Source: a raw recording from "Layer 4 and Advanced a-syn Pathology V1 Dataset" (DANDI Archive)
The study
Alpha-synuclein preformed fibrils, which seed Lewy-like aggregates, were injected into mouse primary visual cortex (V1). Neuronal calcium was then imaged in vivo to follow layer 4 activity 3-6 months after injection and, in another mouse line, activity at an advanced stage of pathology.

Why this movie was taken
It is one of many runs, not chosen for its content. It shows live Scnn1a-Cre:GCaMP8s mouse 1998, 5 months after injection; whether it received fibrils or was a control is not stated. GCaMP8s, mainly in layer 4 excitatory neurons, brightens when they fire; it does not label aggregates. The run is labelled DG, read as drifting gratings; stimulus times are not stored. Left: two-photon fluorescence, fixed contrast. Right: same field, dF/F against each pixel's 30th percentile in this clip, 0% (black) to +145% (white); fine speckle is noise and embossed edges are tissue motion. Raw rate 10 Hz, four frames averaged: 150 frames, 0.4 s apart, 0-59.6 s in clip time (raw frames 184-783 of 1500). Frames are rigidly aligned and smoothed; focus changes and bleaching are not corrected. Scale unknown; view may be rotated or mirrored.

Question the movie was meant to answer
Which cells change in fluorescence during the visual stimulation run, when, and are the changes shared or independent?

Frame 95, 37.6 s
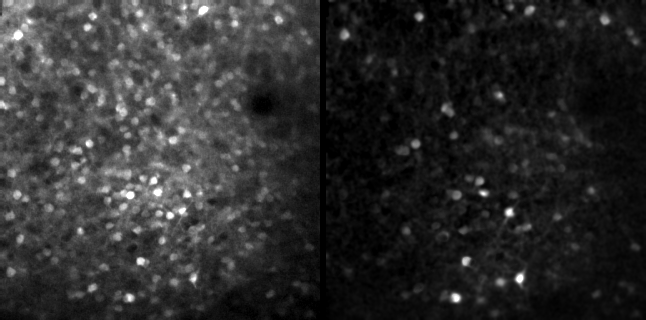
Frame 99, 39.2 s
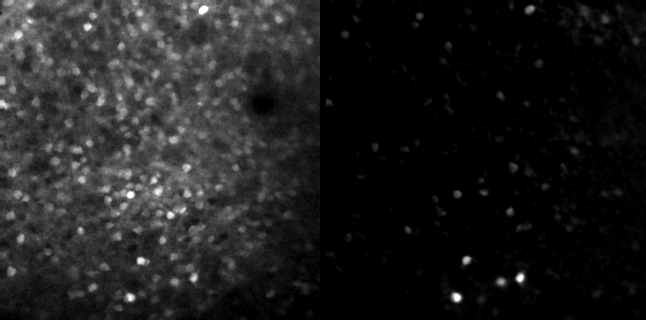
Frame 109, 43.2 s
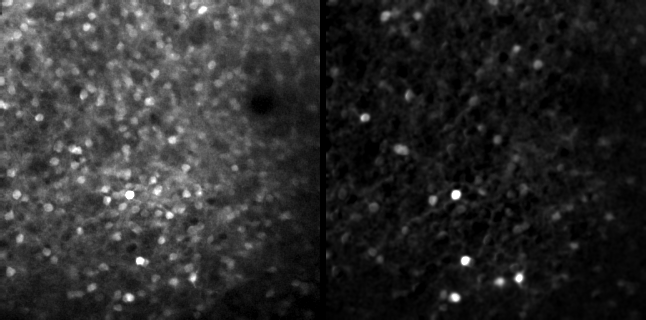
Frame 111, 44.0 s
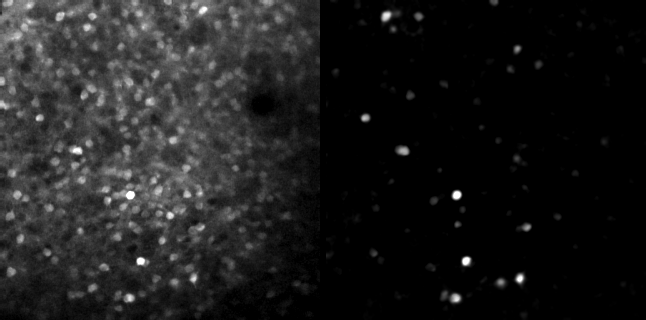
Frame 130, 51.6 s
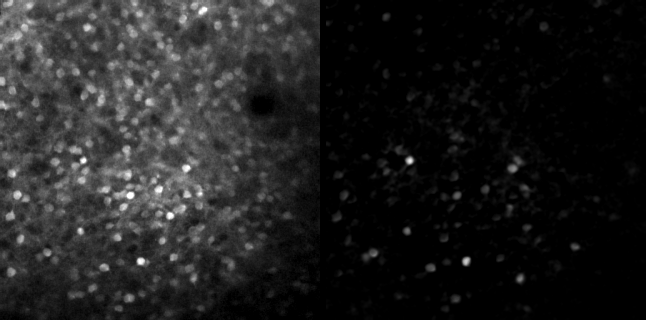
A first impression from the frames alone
A regional group stays active across lulls, rebrightens together, then separates. Seen: three lower neurons stay strong and a fourth holds at 39.2 s while neuropil is at its floor. All four rise in the same 0.4 s step at 39.6 s with local neuropil. Three then fade separately between 44 and about 52 s, while the strongest lasts to about 56.8 s. Established: GCaMP8s decay after one burst is far shorter than this, so calcium entry was probably renewed. Inference: shared tuning or retinotopy, recurrent excitation, a local up-like state, or abnormal excitability. The mouse's treatment is unknown, so pathology cannot be inferred.

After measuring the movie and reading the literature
Four neighbouring neurons stay active for many seconds
In one minute of mouse visual cortex, four loosely neighbouring nerve cells stayed bright together for about 7 seconds (one of them for over 20) and then faded at different times; their shared jump was part of the widest field-wide rise of the clip, and its cause, visual or otherwise, was not testable.

What cannot be tested comes first: stimulus timing, darkness, recurrence of the same cells, and fibril versus control. Two tests came out against a stronger reading. The four cells show no significant 4 s rhythm (0 of 4), and their joint strength does not beat a time-shift null in this movie (p 0.055).

Layer 4 receives the main visual input to the cortex. The first reader saw four cells stay bright through lulls, rise together at 39.6 s and fade apart. All parts are seen in 4 of 4 cells. They are the four most raised of 350 over 37.6-43.6 s. At the 39.2 s lull they keep dF/F of 0.87-1.58 whatever neuropil weight is used. They fall to half at 44.4 (D), 46.0 (C), 46.4 (B) and 57.2 s (A). Local neuropil was low at the lull, not at its minimum.

Could processing produce this? The recording is excerpted (60 s of 150 s), averaged to 0.4 s, baselined within the clip and clipped in the brightest cells. Clipping and averaging can hide dips, so a 'continuous' plateau, above all A's, may be separate bursts. The excerpt prevents a recurrence test. None of these makes four cell bodies brighten 1-2-fold without their surroundings.

Renewed calcium entry is a good inference during 38-44 s. Peaks in other cells halve in 1.6 s (median; 90% within 2.8 s), and only 1 of 108 lasts 8 s. Later it holds mainly for A and C: B and D fall at 2.0 and 3.3 s half-times, near ordinary decay.

The shared rise is ordinary in kind: 37 of 216 active cells rose, the widest step of the clip. The four were among the strongest participants. The zone was not switched on as a whole: 5 of 23 cells joined. The four are closer than chance (p 0.015 after window correction), but that depends on choosing four; the top five, eight or twelve are not clustered.

A 4.0 s field-wide rhythm of cell rises (p 0.006 here and in the same mouse at 6 months) hints at stimulus cycles, but does not survive correction for 12 tests in these movies. Long single-cell runs occur in 4 of 5 other movies; a similarly tight group in 1 of 5. Nothing follows about synuclein.

The nearest known result is co-active ensembles in mouse visual cortex (PMC8376248). What remains is one example in layer 4 with unusually long raised periods, cause untested.

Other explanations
1. Spatially local, self-sustaining recurrent subnetwork: about 12%. For: four-cell distance 45 px, p 0.0007 fixed epoch, 0.015 corrected for window; 5 of the 8 cells above 0.5 dF/F lie in the lower zone; A, B and D correlate at 0.56-0.85 before 34 s, but C at -0.06 to 0.34. Against: the group size was chosen after looking; top 5, 8 and 12 cells are not clustered (p 0.31, 0.18, 0.35); a tighter but different group occurs at 26.4 s; the cells separate.
2. Local up-like state of the whole zone: about 7%. Against: only 5 of 23 detected cells in the zone join (one of them weaker), most others stay below 0.2; far cells have raised epochs too.
3. Abnormal excitability from synuclein pathology: about 6%. Untestable: no treatment or aggregate information. Main movie and rec_16239385 have more long runs than other mice, but so few mice of unknown treatment decide nothing, and the same mouse at 6 months has only 3.
4. Focus, gain, bleaching or slow indicator unbinding as the whole account: about 5%. Against: cell-body restricted, robust to neuropil coefficient, no matching sharpness plateau. Slow calcium clearance may still contribute to the tails of B and D.

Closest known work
Nearest: PMC8376248 (opened): co-active ensembles in mouse visual cortex in spontaneous and grating-evoked activity. Same kind of event; differs in layer 2/3, GCaMP6 and mice outside a fibril study. What is left as new is only one instance in layer 4 with a long (about 9-24 s) raised period.
PMC4974656 (opened): similarly tuned V1 neurons weakly clustered, length constant about 38 um; could explain neighbours co-responding, but our scale is unknown.
PMC10060165 (opened): jGCaMP8s properties and half-decay after visual stimulation; the in vivo half-decay number was not in the passages read.
PMC8643497 (opened): hyperreactive somatosensory cortex 9 months after striatal fibrils, transient kinetics unchanged; different area, layer and injection.
PMC11785254 (opened): raised spiking in layer 2/3 and 5 motor cortex neurons after cortical fibrils; different layer and method.
PMC6971207 (opened): layer 4 Scnn1a-Cre calcium imaging with repeated gratings; no persistent group in the passages read.

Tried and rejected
Focus or regional drift as cause of the plateaus: rejected. A step private to the four: rejected, 37 of 216 active cells rise. Whole-zone activation: rejected, 5 of 23. A 4 s rhythm in the four cells: looked for after C and D seemed to step every 4 s (35.2, 39.6, 43.2, 47.6 s), 0 of 4 significant, so withdrawn. Stimulus locked to absolute run time: phases disagree. Joint strength of four cells against time shifts: p 0.055 in the main movie, not significant; 0.035 in rec_16239385, 0.675 in rec_16239388, 0.09, below 0.005 and below 0.005 in the other mice, so not special to this movie. My first decay estimate accepted only fast falls; replaced by the unbiased one. Not runnable: stimulus alignment, darkness, same-cell recurrence, control versus fibril mice, aggregate staining, spike recordings.

